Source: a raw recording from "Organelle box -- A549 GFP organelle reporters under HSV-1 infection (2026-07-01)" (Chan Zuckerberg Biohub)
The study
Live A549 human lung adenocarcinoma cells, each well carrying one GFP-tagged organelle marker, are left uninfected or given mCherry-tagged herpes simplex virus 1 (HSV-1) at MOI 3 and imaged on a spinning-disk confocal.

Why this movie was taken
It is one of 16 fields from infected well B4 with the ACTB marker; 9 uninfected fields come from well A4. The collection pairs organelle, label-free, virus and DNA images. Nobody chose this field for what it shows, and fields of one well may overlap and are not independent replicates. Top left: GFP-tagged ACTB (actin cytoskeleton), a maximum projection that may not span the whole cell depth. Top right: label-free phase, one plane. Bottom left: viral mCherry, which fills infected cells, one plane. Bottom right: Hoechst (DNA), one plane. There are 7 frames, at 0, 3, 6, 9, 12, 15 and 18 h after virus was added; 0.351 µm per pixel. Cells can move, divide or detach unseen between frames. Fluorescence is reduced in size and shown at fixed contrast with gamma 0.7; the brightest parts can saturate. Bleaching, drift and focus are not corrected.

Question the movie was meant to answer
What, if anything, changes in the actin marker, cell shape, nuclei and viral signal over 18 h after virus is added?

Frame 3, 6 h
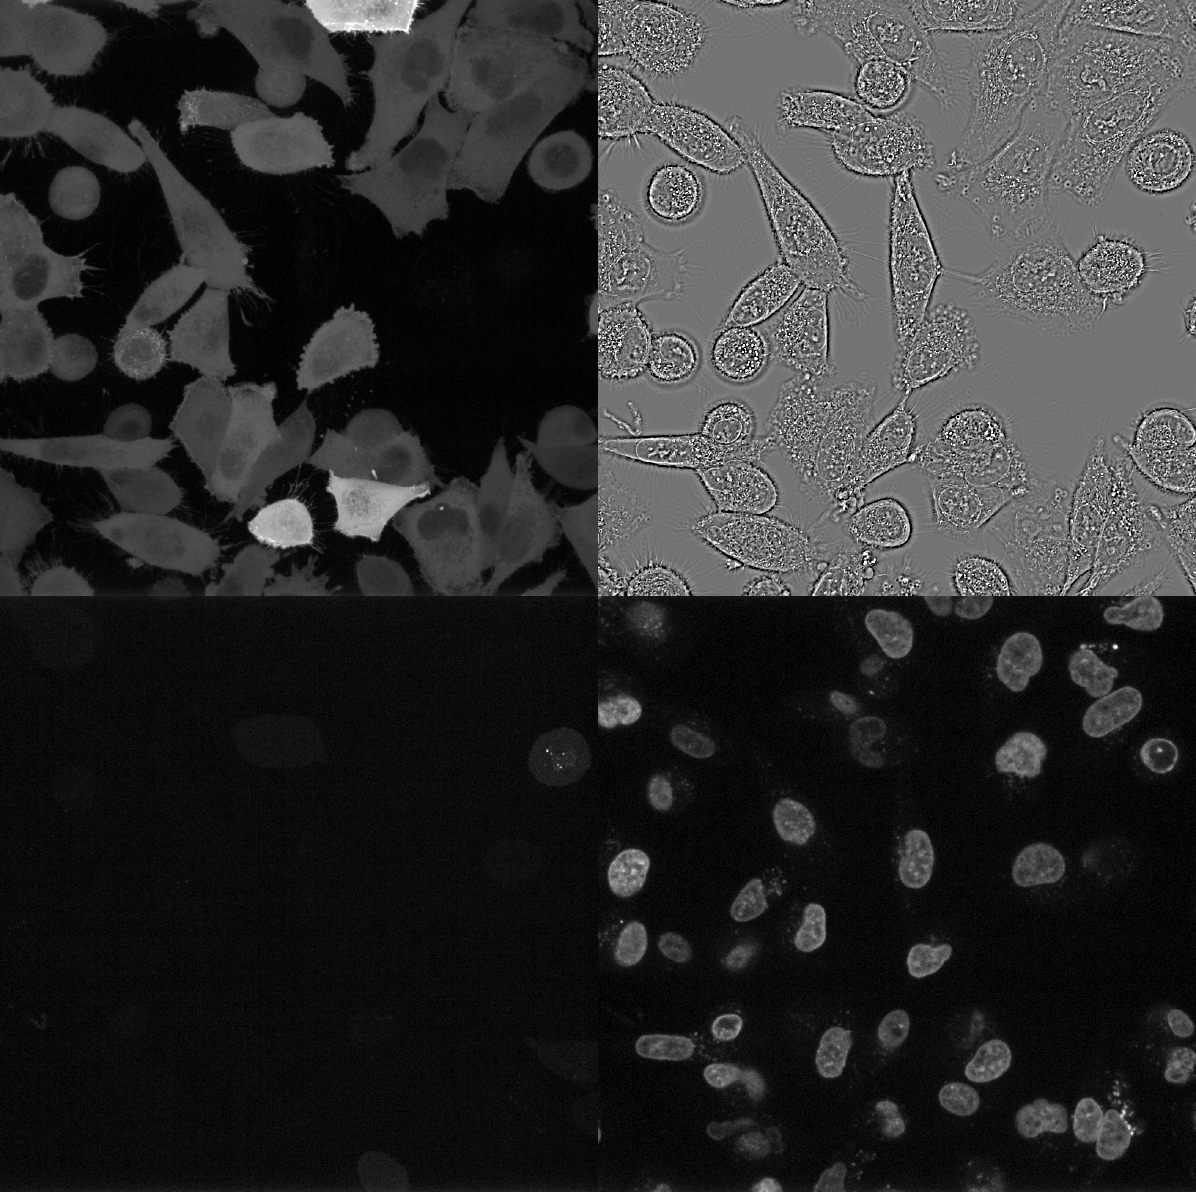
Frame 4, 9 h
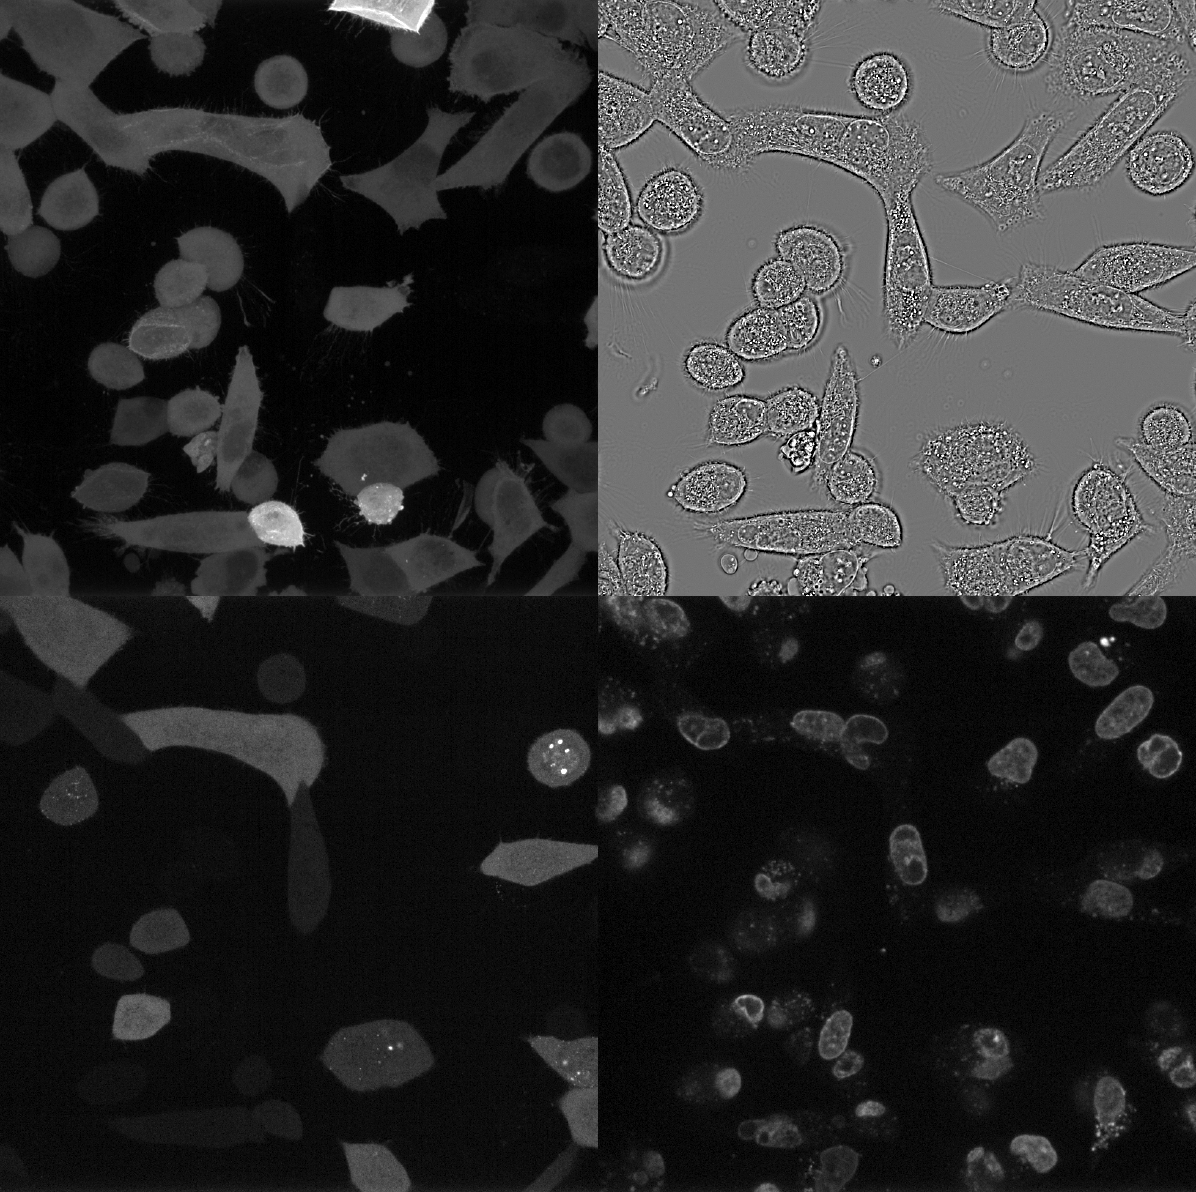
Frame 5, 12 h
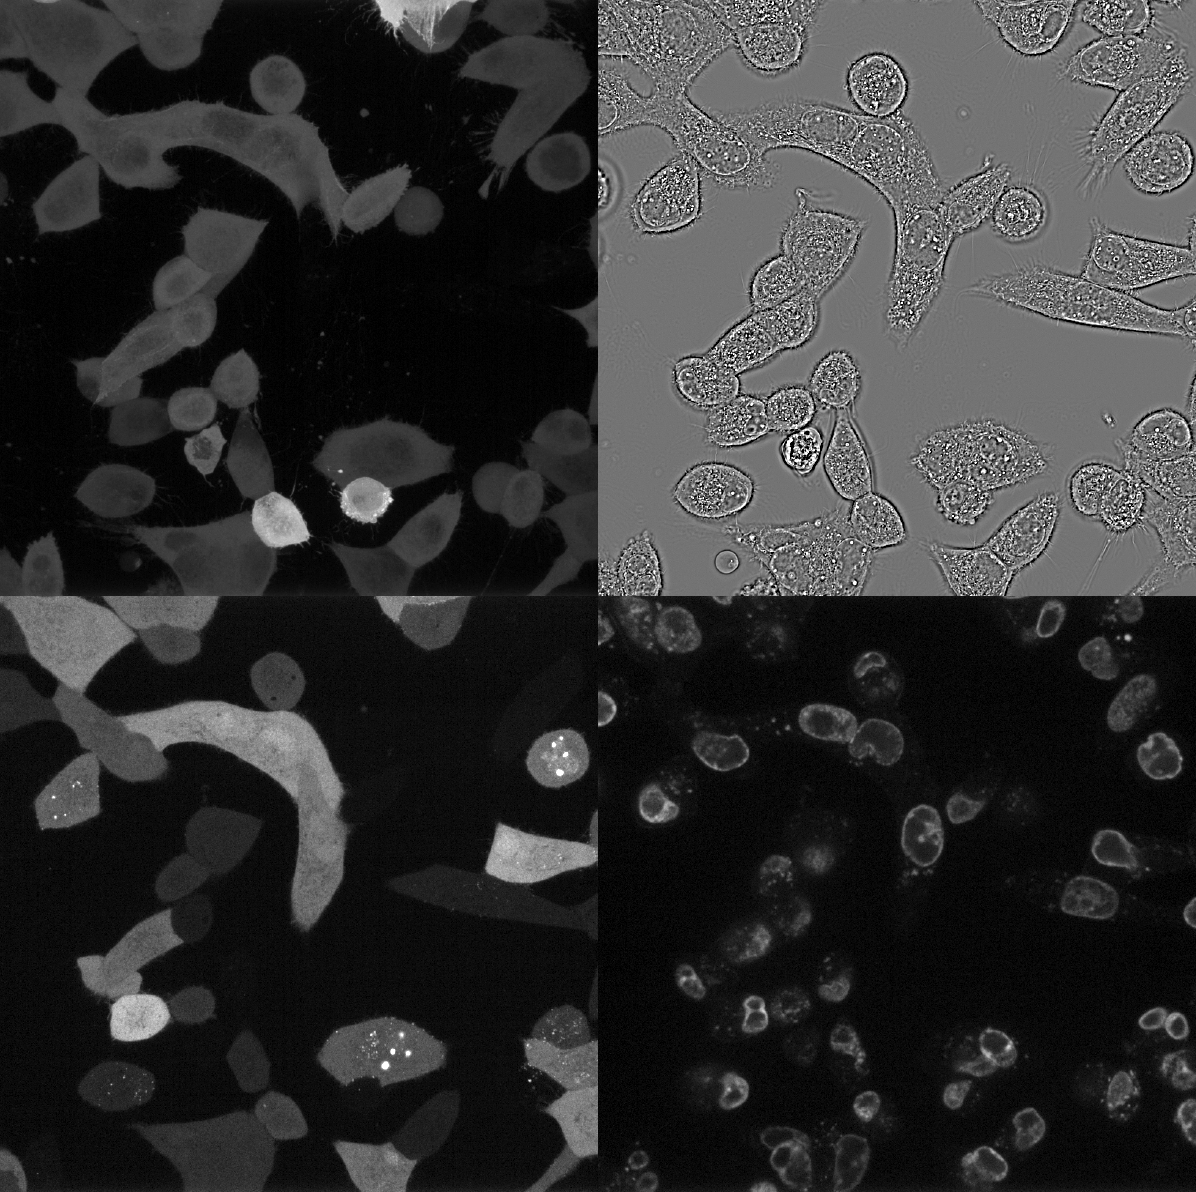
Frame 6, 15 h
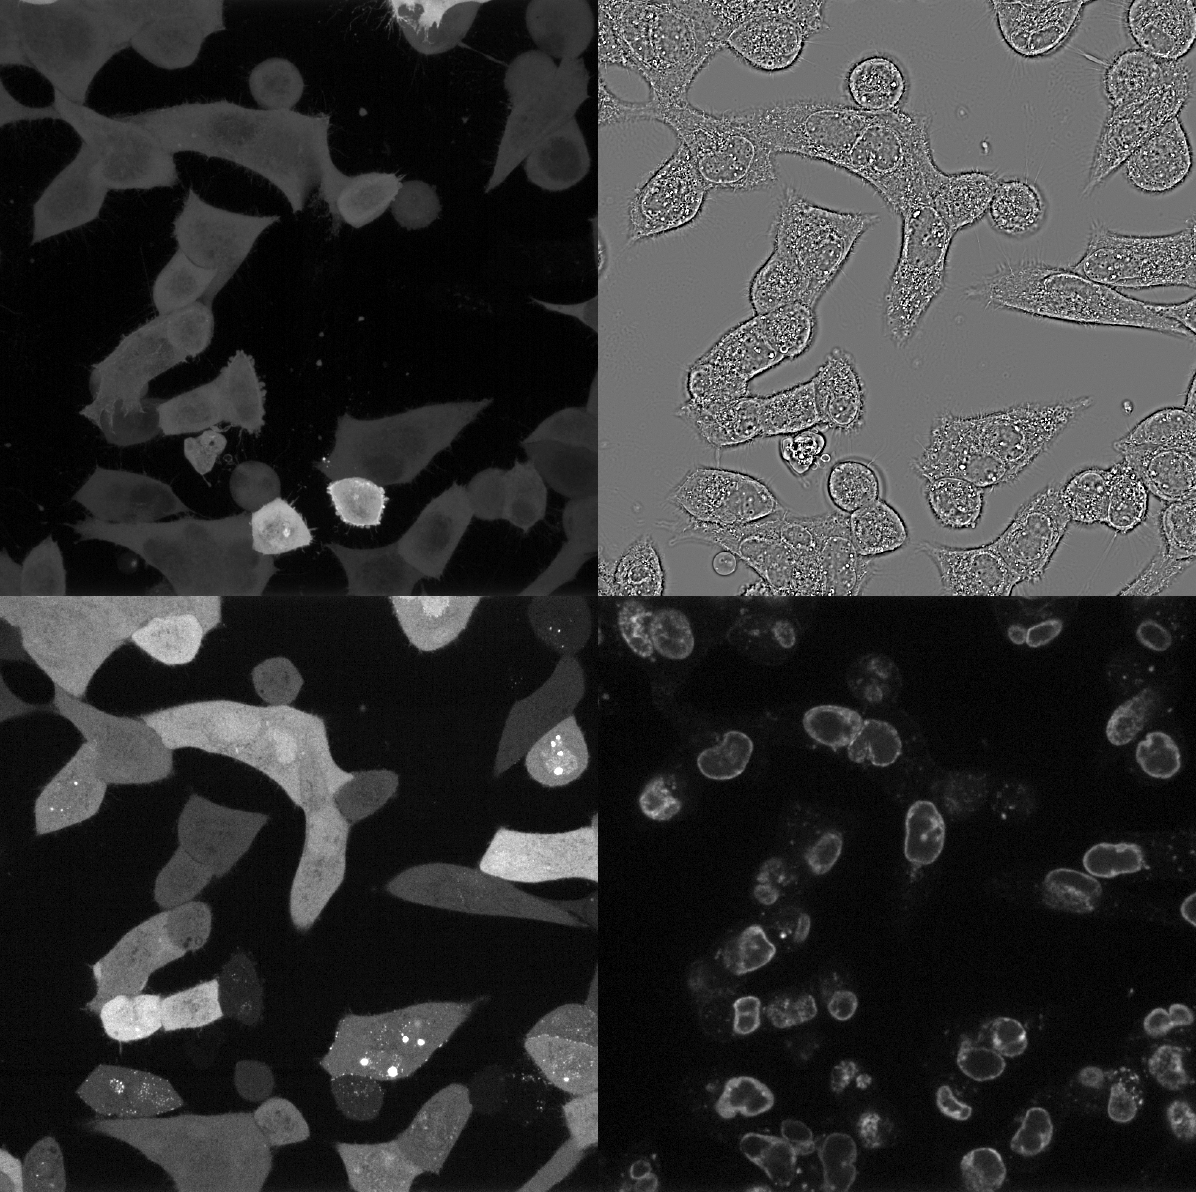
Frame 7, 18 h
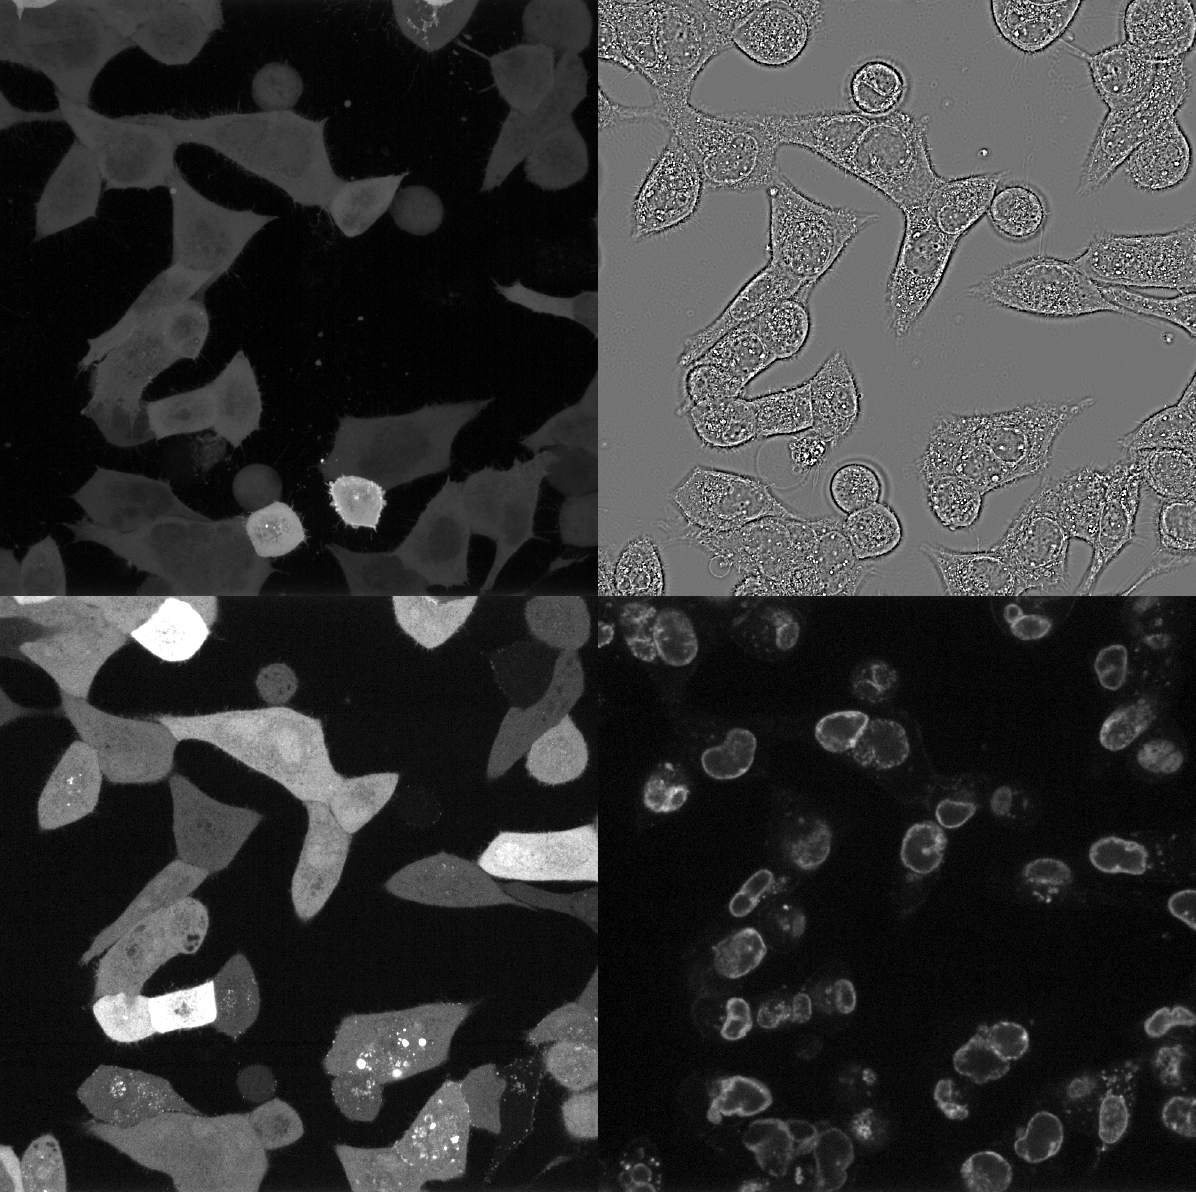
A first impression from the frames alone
Contracted cells spread again while viral mCherry rises. Seen: several cells that were balls at 9 h become angular, block-shaped, spindle-shaped or flat by 12–18 h, while their mCherry goes from dim to strong. Known: HSV-1 cytopathic effect is usually described as progressive rounding and loss of adhesion. Inference: the early contraction is reversible and the actin and adhesion machinery still works during strong viral expression, so early contraction and late cytopathic effect may be separate processes. Total covered area does not recover, so this is a subset of cells.

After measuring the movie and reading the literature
A few HSV-1-infected cells round up, then re-spread
In one well given herpes simplex virus 1, most lung cells shrank by 9 hours, and six hand-picked rounded or compact cells then spread out or became more angular by 18 hours while the viral red signal in them rose, but others stayed round.

The tests that would settle this finding are missing: no mock or UV-inactivated inoculum, no frames closer than 3 h, no adhesion staining, and no unbiased tally of what every ball did. What follows rests on six hand-picked single cells in one infected well, only three of them clearly ball-like with a clean outline.

In that well A549 cells begin as a nearly confluent sheet and retract. GFP-covered area in this field falls from 0.75 at 3 h to 0.42 at 9 h, mostly before mCherry is clearly visible. Two uninfected fields fill steadily instead.

Some rounded or compact cells then spread or turn angular. The mid-left cell goes from a 291 µm² ball at 6 h to a 568 µm² polygon at 18 h as mCherry grey rises from 13 to 122. The second cell of the cluster shrinks further at 12 h, then becomes a long spindle. Three other compact cells also enlarge, but one was partly hidden, one outline is clipped, and one was already oval. In B4_14 an isolated ball at 9-12 h becomes a spindle by 15 h while mCherry rises.

Much also speaks against a general recovery. One round mCherry-positive cell at the top shrinks from 2532 to 2218 px, other balls stay round, and some flat cells round late. Field area recovers only slightly in the main movie, and the rebound in B4_9 and B4_12, which overlap, slips back by 18 h. One lower-right cell contracts and re-spreads without clear diffuse mCherry. The cell beside the long body was probably never a ball at 9 h, and the bottom sheet may be fusion.

So spreading of particular cells during reporter rise is seen. That their actin and adhesion machinery works is inferred. That the virus caused the contraction, or that early contraction and late cytopathic effect are separate, is untested; a handling effect or asynchronous contraction would fit. The projection shows a ball's widest outline, so it would understate rather than create spreading; single-plane mCherry could shift with cell height, though the field median rises too.

No paper accompanies the record. The nearest opened paper reports contraction then re-spreading for vaccinia. A two-phase F-actin response is reported for HSV-1. What may be new is the shape sequence in a few HSV-1-infected A549 cells.

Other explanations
1. Inoculum, medium or handling effect that wears off: about 25%. For: the contraction is field-wide, mostly before visible mCherry, and one cell without clear diffuse mCherry contracts and re-spreads. Against: area is still 0.70-0.75 at 3 h. Not testable: A4 is not stated to be mock-inoculated.
2. Mitotic rounding or incompletely attached cells at the start: about 10% for the mid-left cell, whose earlier state was not tracked; lower elsewhere. Against: no tracked ball became two cells. Chromosome condensation was not scored.
3. Cell swap between frames: about 5% for the mid-left and B4_14 cells at 9-18 h, about 20% in the crowded cluster.
4. Fusion into multinucleate cells: likely for the bottom sheet and long body, about 10% for the counted cells, which keep borders.
5. Asynchronous or repeated contraction and spreading rather than recovery: about 35%, not exclusive of the main reading. For: some flat cells round late, and area rebound slips in B4_9 and B4_12.
6. Focus or display artefact: under 3%.

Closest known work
Nearest: PMC5425256 (opened, passages). Vaccinia-infected HeLa cells contract maximally at about 3 h 40 min and then 'begin to respread'. Same: contraction then re-spreading. Differs: poxvirus, earlier, F11-dependent. Left as new: the same sort of shape sequence in a few HSV-1-infected A549 cells with reporter level, cause unknown.
PMC13431605 (opened, passages): HSV-1 F-actin up at 6 h, down at 12 and 24 h, US3-dependent; no tracked cell spreading in passages read.
PMC6249643 (opened, passages): volume oscillation in vaccinia, not HSV; HSV-1 cytopathic effect from 8-10 h; cites vaccinia rounding early, flattening late.
PMC10385634 (opened, passages): ICP4-linked Rap1b, CDC42 and RAC1; mechanism lead only.
PMC5676043 (opened, passages): HSV-1 single-cell tracking with shape; no re-spreading in passages read.
PMC5686157 (not opened, abstract): cytomegalovirus rounding needs M25.

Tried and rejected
Coarse phase mask over-fills controls; replaced. GFP-or-mCherry union rises late partly because GFP-dark cells become visible in mCherry (main 0.446 to 0.479), so it was not used as evidence. B4_9 and B4_12 as two replicates: rejected, same cells. Bottom sheet and cell beside the long body: rejected as examples. Automatic area of the B4_14 cell failed after 12 h because it touches a neighbour. Unbiased fate tally: not run, no calls remained, so no fraction is claimed.

